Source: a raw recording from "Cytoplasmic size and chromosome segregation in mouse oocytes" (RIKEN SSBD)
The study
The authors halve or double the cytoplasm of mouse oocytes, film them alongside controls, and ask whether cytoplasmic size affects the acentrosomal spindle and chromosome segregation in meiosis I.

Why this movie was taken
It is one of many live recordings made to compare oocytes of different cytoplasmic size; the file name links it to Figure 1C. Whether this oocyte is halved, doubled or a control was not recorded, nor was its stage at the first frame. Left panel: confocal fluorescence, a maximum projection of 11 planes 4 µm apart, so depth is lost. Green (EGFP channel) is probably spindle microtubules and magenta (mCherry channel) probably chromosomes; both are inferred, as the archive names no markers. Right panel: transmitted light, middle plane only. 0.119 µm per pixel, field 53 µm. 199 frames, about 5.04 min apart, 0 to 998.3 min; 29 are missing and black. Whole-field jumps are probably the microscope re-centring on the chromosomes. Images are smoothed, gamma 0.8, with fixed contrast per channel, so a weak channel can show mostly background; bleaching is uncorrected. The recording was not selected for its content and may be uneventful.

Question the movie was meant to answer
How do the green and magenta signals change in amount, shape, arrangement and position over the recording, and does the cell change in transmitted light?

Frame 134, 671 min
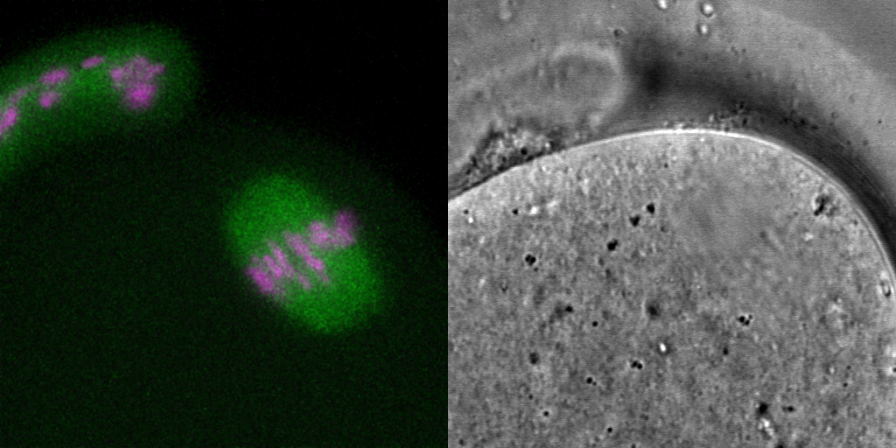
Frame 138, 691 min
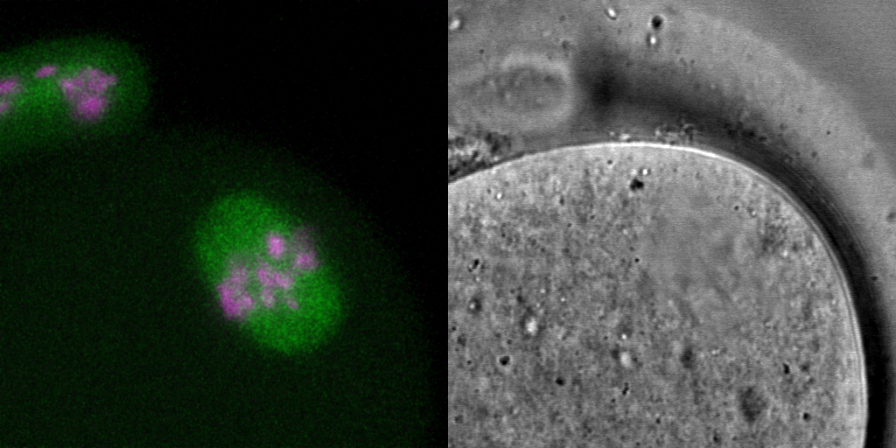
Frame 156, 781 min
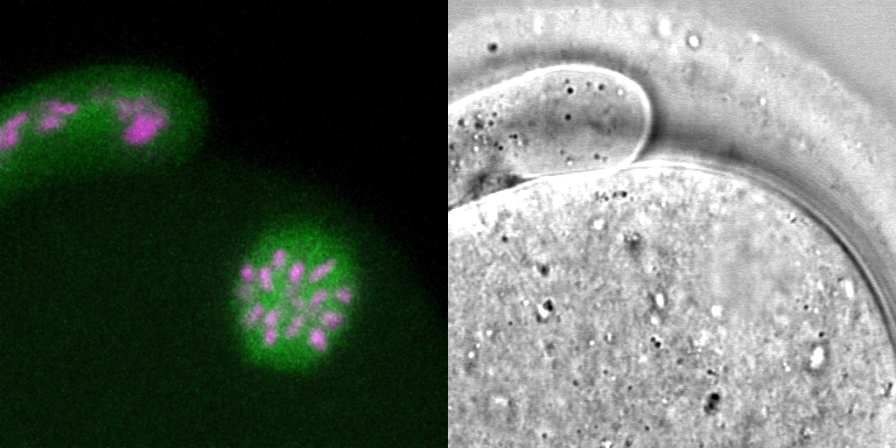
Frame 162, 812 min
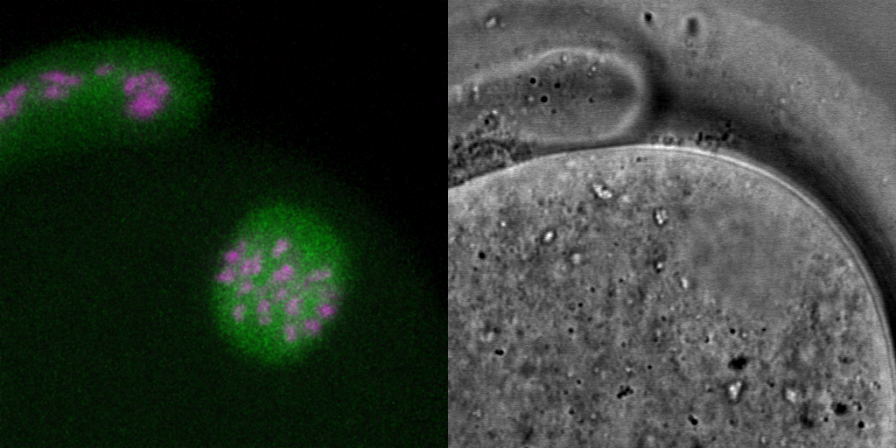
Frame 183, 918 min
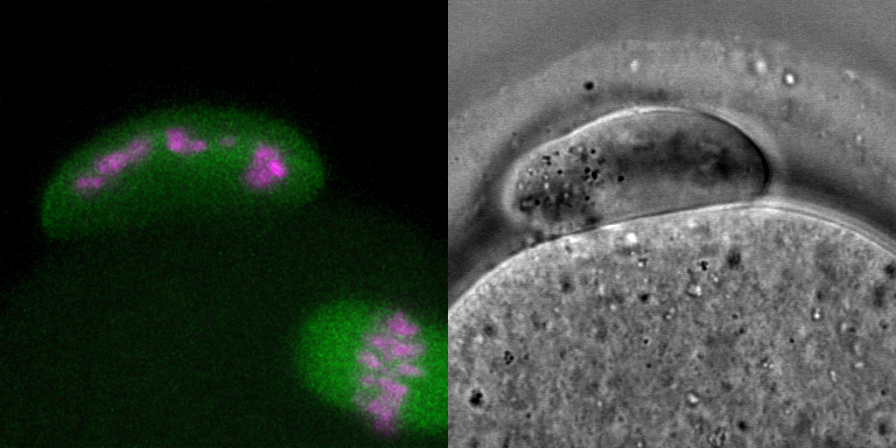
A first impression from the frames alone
Metaphase II spindle turns by about half a circle under the cortex. Seen: between about 640 and 998 min the projected axis turns in one sense through roughly 180 degrees while the polar body shifts little; the dyad rosette and band change together as if the whole spindle tilts and turns. Known: metaphase II spindles are usually held parallel to the cortex. Inference: weak anchoring plus a persistent torque, for example from cytoplasmic flow or uneven cortical actomyosin, could drive it. A consistent sense of turning is less expected from random wobble, although one cell cannot show a bias.

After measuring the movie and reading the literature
Egg's second spindle appears to turn half round
In one mouse egg, the chromosome-separating spindle of the second division tipped away from the cell edge and came back, its outline turning by about half a circle in six hours while the polar body beside it hardly moved; whether its two ends truly changed places could not be tested.

What could not be tested comes first. Depth is lost in the projection, the two spindle poles cannot be told apart, and granule motion is unreadable at five-minute intervals. Whether the spindle's ends truly changed places, and whether it moved through the cytoplasm, therefore remain inferences.

What is seen, in one spindle, is clear. After polar body extrusion the spindle's projected axis turns clockwise by 188 degrees and the chromosome plate by 182 degrees between 640 and 998 min. All 11 half-hour steps go the same way in both channels, though single frames do so only 64-71% of the time.

The motion is tipping, not a flat spin. Midway the spindle shortens in projection and the plate opens into a rosette; then both recover. Registering the dyad pattern gives only about 15 degrees of in-plane rotation while the projected axis sweeps about 105 degrees. This counts against a simple turn in the image plane and suits a spindle swinging obliquely through the viewing direction.

Could the projection have produced the half-turn? Yes, if the spindle tipped almost end-on and fell back. Simulations without a net turn imitate the sweep in 0.6% of runs at 65 degrees of tilt but 22% at 75 and 67% at 85. The measured minimum aspect, about 1.2, points to 40-55 degrees, which makes this unlikely, but the tilt estimate assumes a constant shape. I put a real end-for-end turn at 55%.

Polar-body chromatin stays within 17 degrees of bearing, so oocyte and polar body did not turn together. Slip of the oocyte under a polar body held by the zona is open.

The stage is prometaphase II; a tight plate appears only near frame 193. Weak anchoring fits the estimated 50-57 degree tilt from the cortex and the 12-16 um from spindle centre to edge. A persistent torque is not established: a random walk reaches such a sweep in 0.25-2.9% of runs, and this track was selected for being striking.

It does not repeat: 1 of 4 spindles tracked, 0 of 3 other movies, one of them too short. A neighbour turned up to about 100 degrees the opposite way, in cells that look zona-free and may roll.

The abstract concerns meiosis I; the paper's text was not found. The nearest paper opened, PMC8448345, reports parallel anchoring at arrest and spindle rotation or peripheral spinning after activation. What is left as new is one large reorientation before arrest. Marked poles in 3D would settle it.

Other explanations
1. Spindle tips nearly end-on and falls back without exchange (about 20%). With no net turn, simulated noise gives a false sweep over 150 deg in 0% of runs at peak elevation 52 deg, 0.6% at 65, 22% at 75 and 67% at 85. Those higher tilts predict minimum green aspects of 1.12, 1.04 and 1.01; 1.18-1.2 is seen. So the rejection rests on the tilt estimate, which assumes a constant spindle shape and is itself inferred. The null of a check (0 of 2000) tested only 52 deg and overstated the case.
2. Oocyte slips inside the zona under a fixed polar body (about 20%): not excluded. Granule patches do not match even one frame later (0.33 against null 0.32), while edge patches do (0.70-0.76 against 0.52-0.54), so the test has no power. Rigid turning of oocyte and polar body together is excluded by polar body position (inference).
3. Segmentation or stage artefact (under 5%): stage jumps only translate; two channels agree.
4. Undirected wobble as the cause: a random walk with the observed step size reaches 188 deg in 0.25% of runs, or 2.9% with steps of 10 deg; all 11 blocks of one sense in 0.4%. The track was picked because it looked striking and increments show no positive lag-1 correlation, so a persistent torque is not established (MSD exponent 1.6-1.8, a check, is one track).
5. Spindle disassembly and reformation: green total stays within about 1.1-1.5 million units with a continuous ellipsoid. Unlikely.

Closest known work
Nearest: PMC8448345 (opened passages). MII-arrested mouse spindle is actively kept near and parallel to the cortex, with actin-driven streaming; after activation, anaphase II spindles rotate to perpendicular, and with Bi-2536 10 of 35 spin around the cell periphery. Same: a cortical mouse spindle that reorients. Left as new: large reorientation before arrest, in an unactivated, apparently drug-free oocyte whose spindle is still assembling, 1 of 4 spindles.
PMC3179692 (opened passages): MII spindles usually parallel; anaphase II rotation to perpendicular, blocked by myosin inhibition. Differs in stage and in angle.
PMC3353562 (opened passages): human oocytes, spindle and polar body in different relative positions in 94 of 177 after freeze-thaw. Position after depolymerisation, not axis turning.

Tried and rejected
Pole asymmetry as a marker of exchange: at noise. Granule tracking in transmitted light: no power. Dyad registration: argues against in-plane spin. Automatic unwrapping in sister movies: broken by end-on jumps and centring switches. Rigid rotation of oocyte with polar body: rejected from polar body position. First no-net-turn simulation: too easy, replaced by a check. Circle fits to the short visible arc in early frames: unstable, not used. Integrated green as a sign of spindle loss: none seen.

